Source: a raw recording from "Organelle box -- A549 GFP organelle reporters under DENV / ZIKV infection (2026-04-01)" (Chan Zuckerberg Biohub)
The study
Live human lung adenocarcinoma A549 cells, each well carrying one GFP-tagged organelle marker, were filmed in 3D on a spinning-disk confocal after dengue virus, Zika virus or no virus.

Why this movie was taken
It is one of 18 dengue fields with this marker (wells A3, A4), this one from well A4; 17 Zika and 18 uninfected fields allow comparison. Nobody chose it for what it shows. Left, grey: GFP-SEC61B, marking endoplasmic reticulum, as a maximum projection that may not span the whole cell depth, reduced in size, gamma 0.7, fixed contrast; the brightest parts can saturate. Right: one plane of label-free phase reconstructed from brightfield. 0.352 µm per pixel. There are four frames, at 0, 6, 12 and 18 h after the first; filming began a few hours after virus was added, exact delay and dose not given. No channel reports which cells are infected, and the archive's predicted nucleus and membrane channels are not shown. Cells can move, divide or detach unseen between frames. Bleaching, drift and focus are uncorrected. Fields of one well may overlap and are not independent replicates.

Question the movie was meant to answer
Does the distribution or brightness of the SEC61B signal, or the cells' shape or number, change over 18 h in a dengue-exposed well, and does any change differ from uninfected wells?

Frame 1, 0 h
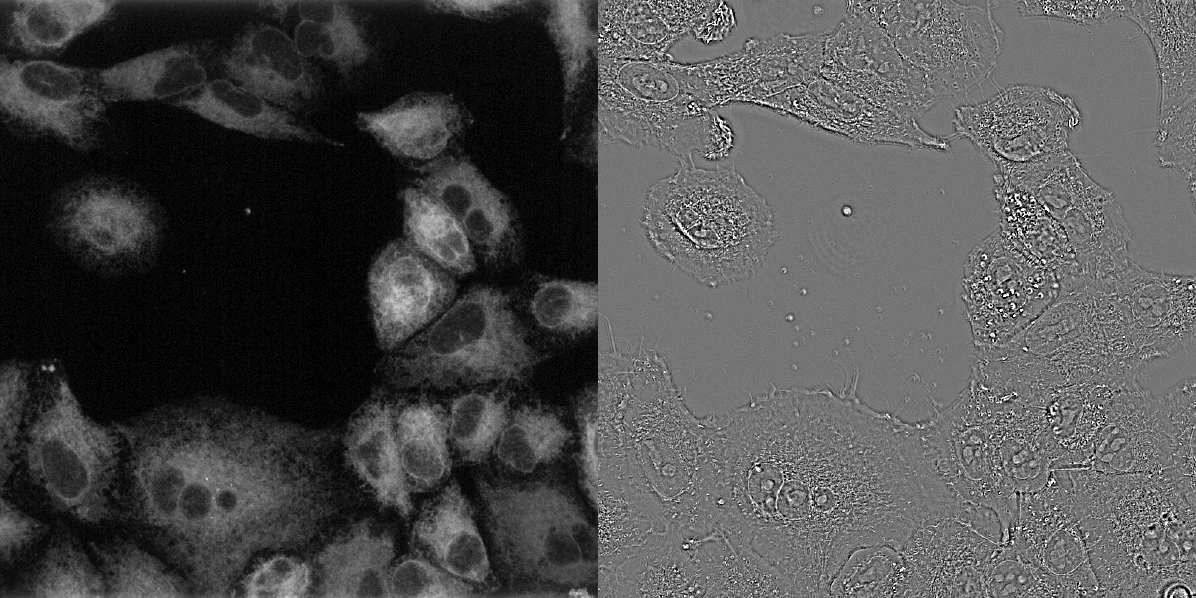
These A549 cells carry GFP on SEC61B, a subunit of the Sec61 channel through which ribosomes feed new proteins into the endoplasmic reticulum. The marker therefore outlines one continuous membrane system, from nuclear envelope to peripheral tubules. From other work, dengue depends on that system: its RNA is translated into a polyprotein at the ER, viral proteins fold ER membrane into replication vesicles, and new particles bud into the lumen. The experiment asks whether this takeover visibly reorganises the ER or harms the cells.

Now, a few hours after virus was added, the ER looks largely ordinary. Most cells show rims around dark nuclei, dense perinuclear ER and a lacy network thinning toward the edges. The cells form a spread, incomplete sheet around open substrate, with one isolated, flattened cell. One very large cell holds at least three nuclear profiles of unequal size and another cell holds two, which probably reflects failed divisions common in tumour lines.

Brightness already differs severalfold between neighbours. Two compact, adjoining cells are brightest, and their phase texture is coarsely granular. They may be thicker, express more reporter or be stressed; infection cannot be inferred. This frame is a baseline for these cells, though not a pre-infection one.

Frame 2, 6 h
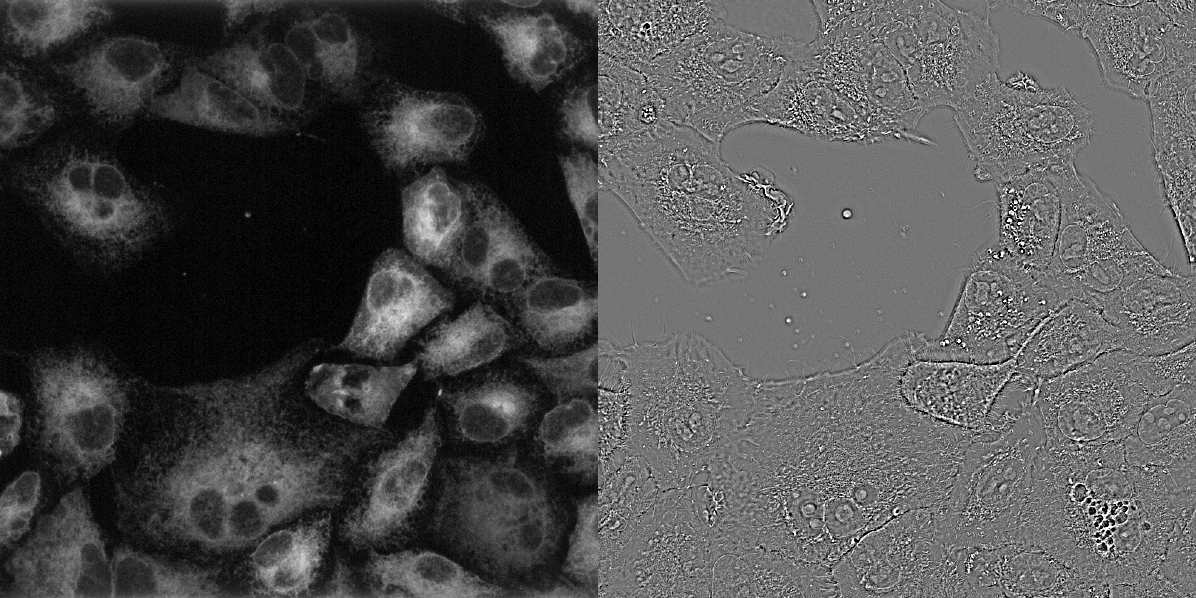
The A549 sheet is mainly rearranging, and no ER change stands out across the field. The formerly isolated cell has spread and polarised, with a ruffled edge toward open substrate and a lobed or multiple nucleus now resolved. The giant multinucleate cell persists with a broad lamella. Most cells keep nuclear rims and reticular ER, often denser on one side of the nucleus. About ten small SEC61B-dense patches, mostly beside nuclei, have appeared, against one at 0 h, but two uninfected fields hold four and eleven by then, so this is not yet a sign of virus.

One cell beside the giant cell is different: its ER forms bright clumps and streaks around dark voids, without a clear nuclear rim, inside a sharply bounded, angular body. Phase shows no nuclear outline or nucleoli there, so division is the likeliest reading; an uninfected field contains a similar angular cell. Retraction under stress is less likely but possible. A large, dim cell nearby now contains a conspicuous cluster of vesicles in phase, probably vacuoles or lipid droplets, where only a few were visible before.

The two brightest cells remain bright, but the lower has spread and looks less granular, which weakens progressive stress as an explanation there. These isolated changes cannot be assigned to dengue.

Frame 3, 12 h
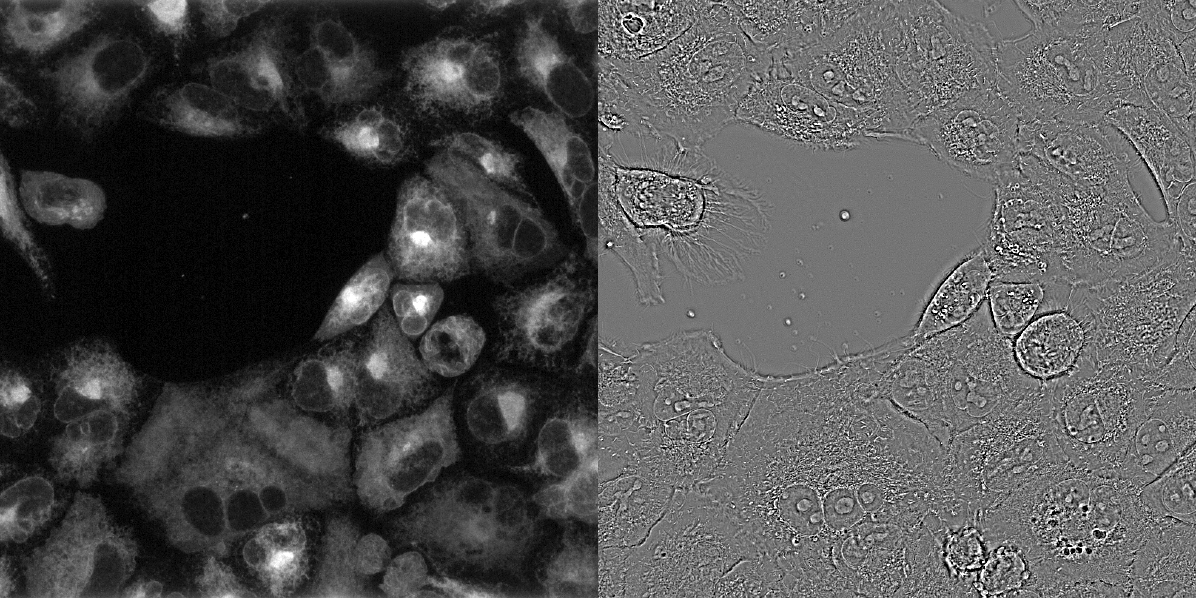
Many of these A549 cells have now gathered ER membrane into a compact mass beside the nucleus, the first change shared across the field. About 30 SEC61B-dense patches, typically near 20 µm², hold about 10% of the ER signal, against 2% at 6 h, while a dimmer reticulum persists around them; a few cells had small precursors at 6 h. Two uninfected fields, with the same reporter and imaging, hold only about 1% in such patches, which argues against the reporter alone or time in culture. In other work, flaviviruses including dengue concentrate ER into perinuclear compartments rich in viral proteins and double-stranded RNA (PMC10754076), so viral remodelling is the best reading. ER stress caused by infection could contribute, and no marker separates them. Many masses lie against dented or lobed nuclei, but uninfected cells have lobed nuclei too. The giant cell lacks a mass, so the response is uneven.

One rounded cell has ER pushed around a dark centre with no nuclear rim, probably mitosis. The formerly spread isolated cell has apparently contracted, leaving radiating retraction fibres. Two small, adjoining, similar-sized rounded cells with rough surfaces near the vesicle-filled cell may be daughters still blebbing after division, or dying. Neither retraction nor rounding identifies infection.

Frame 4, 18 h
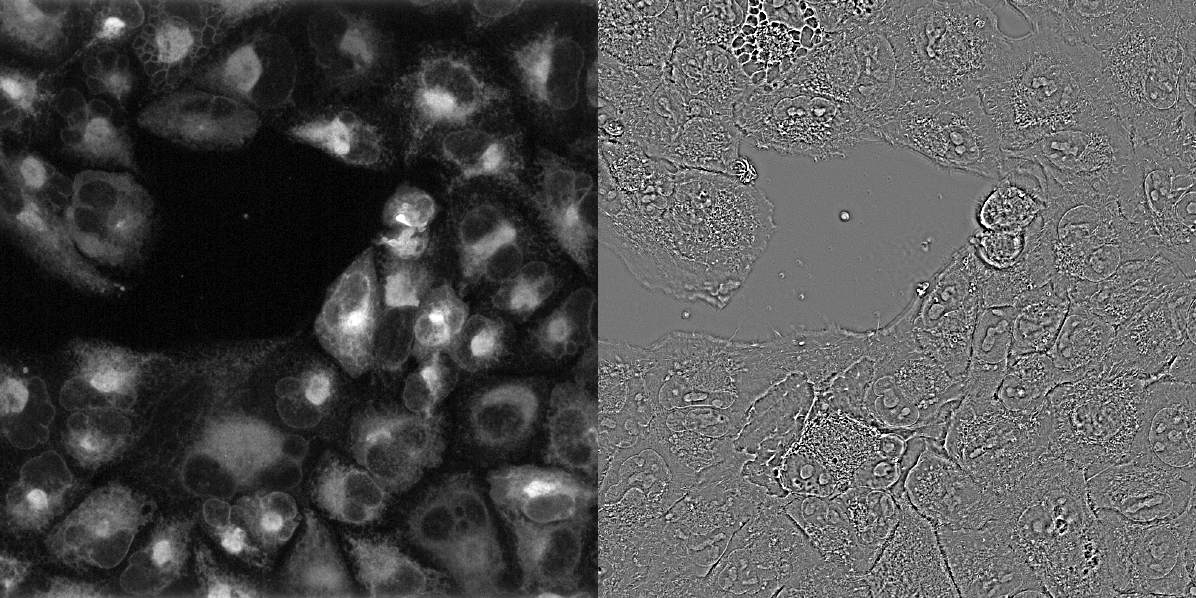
The juxtanuclear ER gathering has spread and enlarged: most A549 cells now pack SEC61B into a dense mass against or between nuclei. The field holds about 38 dense patches with 14% of the ER signal, up from 10%, and their typical area has grown from about 23 to 33 µm². Two uninfected fields still hold under 1%, whereas dengue fields from this well and another reach about 9%, so the gathering goes with dengue exposure. Viral membrane remodelling is the best reading; infection-driven stress may add to it. The giant cell, which lacked a mass at 12 h, now holds a large one, with its nuclei, formerly in a row, separated on either side of it; its lamella is dim. In a probably persisting binucleate cell, a bar of ER separates the nuclei.

Harm remains local. One cell at the far side of the gap from the giant cell is filled with large vacuoles, its ER squeezed into honeycomb walls between them, where no such cell was visible at 12 h; the vacuoles' origin is unknown. The earlier vesicle-filled cell instead has fewer vesicles. Two adjoining rounded cells at the gap edge have clumped, ragged ER and may be dying or newly divided; they lie near where a bright, mass-bearing cell stood at 12 h. The small rounded pair of 12 h is gone, respread or detached. The isolated cell has apparently respread, so its contraction was probably reversible. The sheet shows no obvious wholesale cell loss.

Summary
SEC61B is part of the channel that feeds new proteins into the ER, so the reporter follows membrane that dengue is known to use for making viral proteins, replicating RNA and assembling particles. At 0 h, already hours after exposure, most A549 cells had nuclear rims, dense perinuclear ER and a lacy periphery, with large differences in brightness between neighbours. By 6 h cells had moved and spread, and the few small ER-dense patches were no more common than in uninfected fields. At 12 h many cells held a compact ER mass beside the nucleus, and by 18 h such masses were larger and more common; even the giant multinucleate cell had gained one. Two uninfected fields with the same reporter formed no comparable masses, and two other dengue fields did. Viral concentration of ER membrane is therefore the likeliest cause, with infection-driven stress a possible contributor. The sheet survived and partly closed its gap, with only scattered rounded or vacuolated cells.

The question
Yes for distribution. SEC61B moves from a diffuse perinuclear network into juxtanuclear masses: dense patches held 0.2, 2, 10 and 14% of the ER signal at 0, 6, 12 and 18 h. Two uninfected fields, one from each control well, never exceeded about 2%, while two other dengue fields, from this well and another, reached about 9% by 18 h. One Zika field stayed below 2%. Overall brightness does not separate the groups: mean signal over cell-covered area rose about 3% here and 11 to 13% in the uninfected fields, so this is redistribution rather than a general gain. Away from the masses the ER looks sparser here, and median signal fell about a tenth, but it did not fall in the other two dengue fields. Lobed nuclei are also common without virus, so nuclear shape is not clearly a dengue effect. Cell outlines change individually, without a shared trend. By eye, cell profiles rise from roughly 30 to 50, while open substrate falls from 25 to 9% of the field; uninfected sheets also close their gaps. Division and migration cannot be separated. No marker shows infection, and few of the 18 fields per group were compared.

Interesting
1. The giant cell forms one main ER mass among several nuclei, and a binucleate cell probably has one between its two. ER may be collecting at one shared site rather than around each nucleus. A microtubule-organising centre is an obvious guess, but Zika replication compartments moved toward the nucleus and merged even when microtubules were disrupted (PMC10754076), so viral proteins may gather the membrane themselves. The pattern is clear; the mechanism is a guess. Staining for centrosomes, dengue NS3 and double-stranded RNA, plus nocodazole treatment, would test it.

2. At 18 h some cells lack a compact mass, including the respread isolated cell and an elongated cell at the gap edge. They could be uninfected, infected later or expressing less reporter. The unevenness is fairly certain, its cause unknown. Staining the same cells for viral antigen would test whether mass and infection coincide.

3. SEC61B outlines the vacuoles of one cell at 18 h. The vacuoles could be swollen ER, as reported for Zika in other cells (PMC6971992), or endosomes or lipid droplets squeezing ER between them. The vacuolation is clear, its origin uncertain. A luminal ER marker, LAMP1, a lipid dye and electron microscopy would distinguish these; more uninfected fields would give the background rate.

